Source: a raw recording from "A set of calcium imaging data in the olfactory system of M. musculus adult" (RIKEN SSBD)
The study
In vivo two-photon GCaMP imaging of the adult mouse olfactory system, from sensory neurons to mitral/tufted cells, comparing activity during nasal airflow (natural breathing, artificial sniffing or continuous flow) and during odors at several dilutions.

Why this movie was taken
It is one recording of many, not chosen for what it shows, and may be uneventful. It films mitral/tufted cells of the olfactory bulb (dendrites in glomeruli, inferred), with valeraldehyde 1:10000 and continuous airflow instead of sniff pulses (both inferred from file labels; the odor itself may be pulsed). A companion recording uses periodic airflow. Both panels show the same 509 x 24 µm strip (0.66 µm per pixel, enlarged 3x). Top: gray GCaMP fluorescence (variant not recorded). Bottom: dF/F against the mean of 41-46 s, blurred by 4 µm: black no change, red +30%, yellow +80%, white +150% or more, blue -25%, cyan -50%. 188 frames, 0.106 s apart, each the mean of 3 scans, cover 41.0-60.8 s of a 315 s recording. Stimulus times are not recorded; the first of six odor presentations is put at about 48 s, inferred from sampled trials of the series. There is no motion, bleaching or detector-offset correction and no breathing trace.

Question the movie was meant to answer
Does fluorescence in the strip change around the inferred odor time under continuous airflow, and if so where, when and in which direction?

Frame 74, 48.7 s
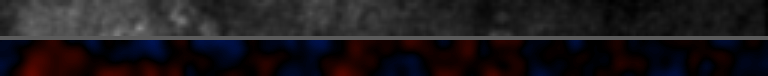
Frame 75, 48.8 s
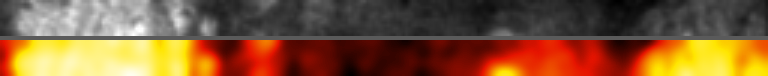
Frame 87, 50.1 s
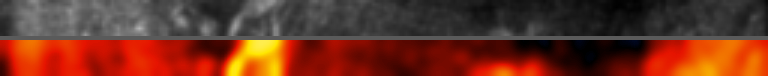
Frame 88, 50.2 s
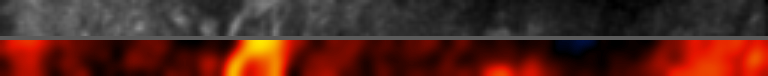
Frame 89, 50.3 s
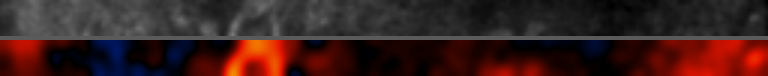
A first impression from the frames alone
The odor-time response comes as two bursts about 0.6 s apart although the airflow is labelled continuous. Frames: all territories peak near 49.0-49.2 s, sag at 49.4-49.5 s, peak again at 49.7-49.8 s, then stop, with no third burst. The bright end shows no rhythm of this period before or after. The spacing is close to the 0.6 s air-pulse period of the companion recording, which also gave two large peaks. Inference: continuous airflow may still deliver odor in two pulses (valve timing, leftover sniff modulation). Alternatively the bulb circuit itself produces a burst, inhibition and second burst at a sniff-like interval, possibly kept from earlier periodic stimulation. The second reading would be the interesting one. The match could be chance from a single presentation.

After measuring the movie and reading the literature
Odor makes two bursts despite steady nasal airflow
In one odor presentation, all 48 segments of the imaged mouse olfactory bulb strip brightened twice about 0.6 seconds apart although the airflow was labelled continuous, but with no record of odor or airflow we cannot tell whether the brain or the odor delivery made the double burst.

The tests that would decide the cause could not be run: there is no odor or flow trace, no second continuous-airflow presentation, and the probable source paper could not be read. What follows is one event in one strip.

What is seen. Around the inferred odor time the strip lights up twice. All six regions rise between frames 74 and 75, peak at about 49.05-49.15 s, dip, and peak again at about 49.6-49.8 s. The dip exceeds five times the pre-odor noise in 48 of 48 bins, and none shows a third burst. Clipping, lateral motion and repeated frames do not explain it. Fine structure at the dip matches that of a similarly bright later frame, arguing against focus change, and the middle territory runs 0.1-0.15 s late at each rise and at the dip. Averaging three scans cannot create a dip of several frames.

How close to 0.6 s. Peaks are 0.605 s apart, but rises are 0.66 s apart. Only 16 of 48 bins have a rise interval of 0.55-0.65 s, against 48 of 48 in the periodic companion. The match to the sniff period is therefore approximate, and locking is not shown.

Is there a hidden sniff? Outside the response the 0.6 s component is at most 2.4% under continuous flow, against 12-52% in the companion. The companion adds a third burst in 22 of 48 bins. Steady leftover sniffing is unlikely; flow disturbance only during the odor remains possible.

What is untested: the cause. Places that rise late in the first burst rise late in the second (r = 0.90), and the response ends at about the same time as the companion's. This leans slightly toward a shared double input, such as a fluctuating odor pulse. Against that reading, the interval shortens where the response is larger (r = -0.59) and varies nearly twice as much as under true external pacing, as circuit or receptor dynamics might produce. Bulb-wide inhibition would also be shared. I put the two readings at about 45% and 33%.

Nearest opened paper: PMC6597857 reports multiphasic mitral/tufted responses to single inhalations. Following of odor fluctuation is also known, and continuous odorless flow gave no slow rhythm in rats. What is left is a double burst under airflow labelled continuous, once.

Verdict: observation confirmed; cause cannot be told; interest modest. The other five presentations and a photoionization trace would settle most of it.

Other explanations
1. Circuit or receptor dynamics, about 33%: onset burst, adaptation or inhibition, recovery. For: no airflow rhythm outside the response; interval depends on amplitude (r = -0.59); multiphasic mitral/tufted responses are published and are rare or absent in sensory axons (PMC6597857). Against: both bursts appear in all bins over a fourfold amplitude range; n = 1 presentation.

2. Leftover sniff-cycle modulation of the 'continuous' flow, about 10%. For: peaks at about 49.05 and 49.65 s fall near the companion's extrapolated baseline peaks of 49.00 and 49.60 s, though a shared clock is not known. Against: no 0.6 s component before or after (<=2.4% against 12-52%); third burst in 0 of 48 bins against 22 of 48 in the companion; rise intervals too long. Flow disturbance only during the odor is not excluded.

3. Odor or valve ON and OFF transients, about 8%. For: exactly two events. Against: the companion has a full second burst at 49.6-49.7 s and a third near 50.3 s, suggesting odor still present when the second continuous burst began (49.45-49.64 s); lingering odor could weaken this argument.

4. Sniff rhythm stored from earlier periodic stimulation, about 2%. No test possible; trial order unknown. Rise interval of 0.66 s rather than 0.60 s is mildly against.

5. Motion, focus, clipping, splicing or averaging, about 2%. Against: checks.

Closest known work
Nearest opened: PMC6597857 (passages by keyword). Two-photon GCaMP with artificial inhalation; single odor inhalations can give multiphasic mitral/tufted responses, rare or absent in sensory neurons. Differs: inhalation pulses, not continuous flow. What is left as new: a two-burst response shared across one strip under airflow labelled continuous, once.

Others, all opened and read by keyword passages only:
- PMC3027679: rat, artificial nasal airflow; continuous deodorized flow gives no slow LFP rhythm, like this baseline. No continuous-flow odor pulse.
- PMC3432043: states that slow patterning was not observed during continuous odor stimulation (citing older work); a double burst sits uneasily with it if the odor was smooth.
- PMC8127944 and PMC9145232: mitral/tufted activity follows fluctuating odor. Same kind of response if the input was double; differs in measured or deliberate fluctuation and natural breathing.
- PMC13330860: theta organised within a long human sniff; different species, signal (LFP), measured across many sniffs.
- PMC8059884: diverse glutamate input dynamics, including adaptation and biphasic patterns; inhalation-driven.
- PMC7378796: sniff-locking of bulb neurons; cites Iwata 2017.
Not opened, from memory and a reference list only: Schoppa and Westbrook 2001 on slow mitral oscillation.

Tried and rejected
Clipping, lateral motion, repeated frames and axial motion (fine-structure comparison): rejected as causes of the dip. A steady 0.6 s rhythm in the continuous movie: not found, while the same fit is positive in the companion. Locking to exactly 0.6 s: not supported, since rise spacing is 0.66 s and only 16 of 48 bins lie in 0.55-0.65 s. Amplitude-independent spacing as proof of shared input: failed, r = -0.59. The reader's 'companion also gave two large peaks': incomplete. My earlier wording that the third companion burst is in most regions is now given as a count, 22 of 48 bins above 3 SD. Could not be run: other presentations, concentrations, odor or flow traces. The tenth permitted search was used before a check, which returned nothing.

